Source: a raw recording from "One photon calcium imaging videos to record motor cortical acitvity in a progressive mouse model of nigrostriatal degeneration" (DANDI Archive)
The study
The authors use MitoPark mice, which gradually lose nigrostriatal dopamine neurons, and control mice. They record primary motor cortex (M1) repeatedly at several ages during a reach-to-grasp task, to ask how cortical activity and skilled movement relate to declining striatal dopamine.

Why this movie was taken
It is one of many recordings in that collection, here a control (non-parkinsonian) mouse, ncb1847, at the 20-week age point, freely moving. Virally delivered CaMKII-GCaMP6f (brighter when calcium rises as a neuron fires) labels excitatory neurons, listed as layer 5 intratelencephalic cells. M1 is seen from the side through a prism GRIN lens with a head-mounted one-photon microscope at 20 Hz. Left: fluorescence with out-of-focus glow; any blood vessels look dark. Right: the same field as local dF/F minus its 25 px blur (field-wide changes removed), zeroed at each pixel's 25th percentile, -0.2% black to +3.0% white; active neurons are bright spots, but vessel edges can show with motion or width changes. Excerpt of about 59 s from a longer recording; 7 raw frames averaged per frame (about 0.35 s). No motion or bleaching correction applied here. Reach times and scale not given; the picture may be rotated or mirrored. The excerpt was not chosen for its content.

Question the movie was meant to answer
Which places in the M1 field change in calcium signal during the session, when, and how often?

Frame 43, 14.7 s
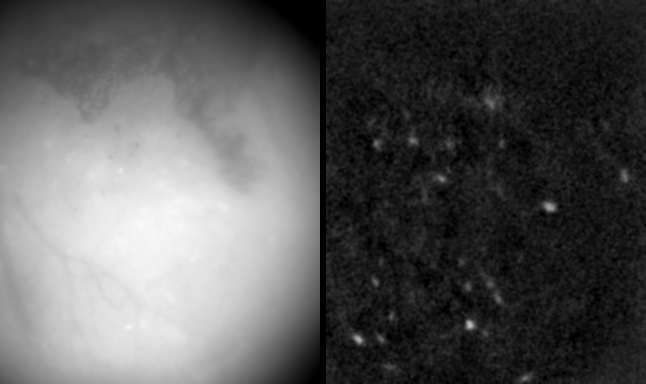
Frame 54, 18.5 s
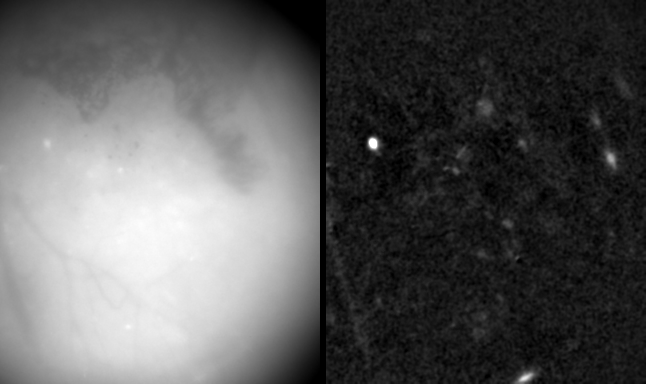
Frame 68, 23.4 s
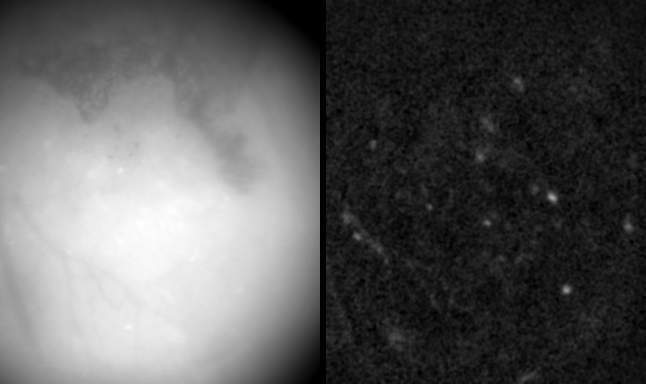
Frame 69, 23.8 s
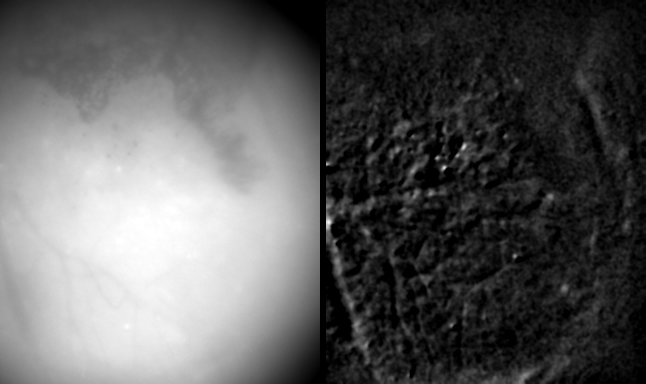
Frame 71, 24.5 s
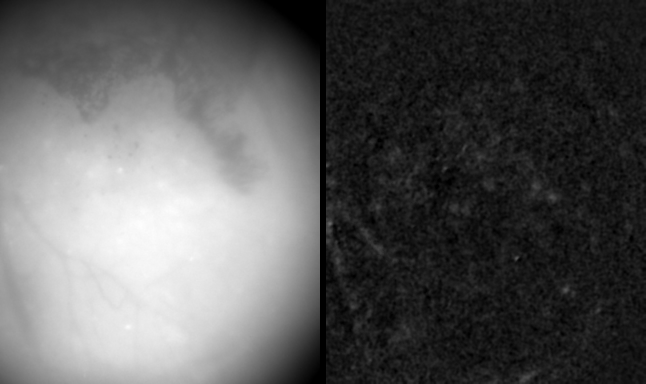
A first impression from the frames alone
The same widely separated cells become active together in two epochs about 40 s apart. In the frames, the dominant neuron and the cell nearer the dark tissue are both above baseline at 10.1, 13.3, 54.2 and 56.0 s, and the close neighbour joins at 10.1, 54.2 and 56.0 s. In the sheets, the cell nearer the dark tissue is not clearly active between about 15 and 53 s. The dominant neuron fires alone at 16-20 and 46-48 s, so this is not one optical source or simple glow. In the first epoch the two main cells alternate, with the cell nearer the dark tissue leading. Inference: a loosely ordered assembly may be re-engaged, perhaps around one behaviour. The dominant neuron is often active, so chance overlap is a serious alternative, and the 13.3 s source at its site could be a very close neighbour.

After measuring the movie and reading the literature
Far-apart cells twice active together, possibly by chance
In a mouse's motor cortex, widely separated cells lit up together twice about 44 seconds apart, which is suggestive, but one of them is active so often and so many groupings were available to notice that two joint events in a one-minute clip cannot be told from chance.

Motor cortex cells often fire in loose groups around movements, so the same distant cells lighting up twice could be a group being called up again. The tests that would settle this, the full 20-minute recording and reach times, are not available, so the cause is untested.

What is seen: the dominant cell A and the cell B near the dark tissue, 129 px away, start together in 2 of B's 2 bouts, near 9 s and 53 s, with B's neighbour C close in time. The spots are compact, A and B show lit processes, nearby patches are flat and the image barely moves at the joint onsets. A also fires without B in 4 of its 6 onsets, so this is not one source.

Two parts of the description fail. The 13.3 s event at A's site belongs to a neighbour about 2.5 px away, which fires again at 37 s, so the alternation disappears. And the order does not repeat: B leads A by 0.45 s, then the two fall within one frame.

Is the double coincidence more than chance? The evidence is mixed. For chance: A is busy and B rare; shifting A's onsets matches both bouts in 2.5 to 12% of shifts depending on tolerance, automatic onsets give p = 0.16, ordinary correlation gives p = 0.077, and A-B ranks 589 of 3,658 distant pairs. Against chance: these two windows share three detected sources, A, B and a weak one at (246,100), where about half a source is expected (p = 0.006-0.019), and only 1 to 3.4% of well-separated window pairs share as many. A and B also co-rise at zero lag (p = 0.026, but 0.10 allowing two frames). Those values take the windows as given, yet they were picked by eye; other windows share up to five sources and shifted data often more. In the same mouse at 18 weeks the nearest matching cells have no joint onset, with identity inferred.

As a population, distant sources repeat coincidences more than shifted traces do in this movie and 3 of 5 others, and this survives moderate removal of motion-sensitive sources, though not a stricter filter in this movie.

The source paper measures pairwise synchrony as distributions and finds no group difference. The nearest opened paper defines recurring cortical ensembles with the same shift method. What would be new is only this trio. Verdict: a real double coincidence, chance more likely than not (about 60%), shared drive not excluded (about 35%), ordered assembly unlikely.

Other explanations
1. Shared behavioural or network drive engages A, B and others, about 35%. For: the evidence against chance above; distant sources repeat coincidences more than shifted traces (56 v 23.5 pairs; 29 v 11.0 after removing sources correlated with image shift at |r| >= 0.3). Against: with the stricter limit of 0.2 the excess here is not significant (5 v 3.2, p = 0.21), though few sources remain; no behaviour times; A-B is not exceptional among pairs.
2. A fixed ordered assembly with B leading, under 3%. Against: order not repeated; the 13.3 s member is another source.
3. Artefact producing the named events, under 3%. Against: compact spots with processes, flat controls, little movement at either onset. C's slow baseline does correlate with image shift (r about -0.43), so C is the least secure member.
4. A specific A-C link. All 6 hand-listed A onsets have a C onset within 1 frame; automatic onsets give 3-5 of 8, p = 0.025-0.28 by threshold, and dedicated-ROI rise correlation r = 0.32, no shift as high, with C leading by about a frame; motion-masked p = 0.032. Rank 423 of 3,658. Unresolved and post hoc.

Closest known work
PMC8376248 (opened; nearest): mouse visual cortex L2/3, two-photon; coactive pairs defined against 1000 circular shifts, ensembles recurring within a session and over weeks. Same kind of claim and test; differs in area, layer, method and amount of data.
PMC13252005 (opened; source paper): same recordings, pairwise synchrony as distributions; differs in not following particular groups.
PMC10601372 (opened, passages): M1 L5a IT ensembles stably encode a lever pull; differs in being about movement encoding.
PMC4575076 (not opened, abstract): reactivation of rat motor cortex ensembles in sleep after skill learning.
Left as new: only this trio at these two times, which two events cannot establish.

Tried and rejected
Motion as source of the named events (shifts small at both joint onsets). One optical source (A fires without B in 4 of 6 onsets). The 13.3 s event as A (offset about 2.5 px, B centre stable). Fixed order.
DATA HANDLING: averaging 7 raw frames limits timing to 0.35 s, so order within a frame is untestable and separate spikes can look joint. The 25 px blur subtraction cannot itself create joint events 129 px apart, but it removes field-wide signal, so a diffuse common drive would be hidden. One-photon side view through a prism can stack cells, as at A. The 59.5 s excerpt gives B two bouts only. Display clips at 3.0 %.
18-WEEK TEST: same field recognisable, local offsets 30-38 px in x and -11 to -19 px in y; nearest sources to predicted A, B, C were 7.2, 2.2 and 8.5 px away; onsets A 2.1, 33.2, 35.7, 53.6 s, B 38.8, 49.3 s, C 29.7, 40.9 s: no joint onset.
CONTROLS: the correlation test does find coupling elsewhere (source above A with the cell at (221,206), r = 0.84, shifted 95% limit 0.29), though part falls in a motion period. The highest-ranked automatic pairs include vessel and moving-texture sites. Pair excess in other movies after removing sources correlated with motion at 0.3: ncb1818 62 v 39.1, ncb1907 120 v 69.5, MitoPark ncb1899 43 v 27.7; none in ncb1847 at 18 weeks (3 v 2.6) or MitoPark ncb1855 (1 v 1.9). At 0.2, significant only in ncb1907 and ncb1899.

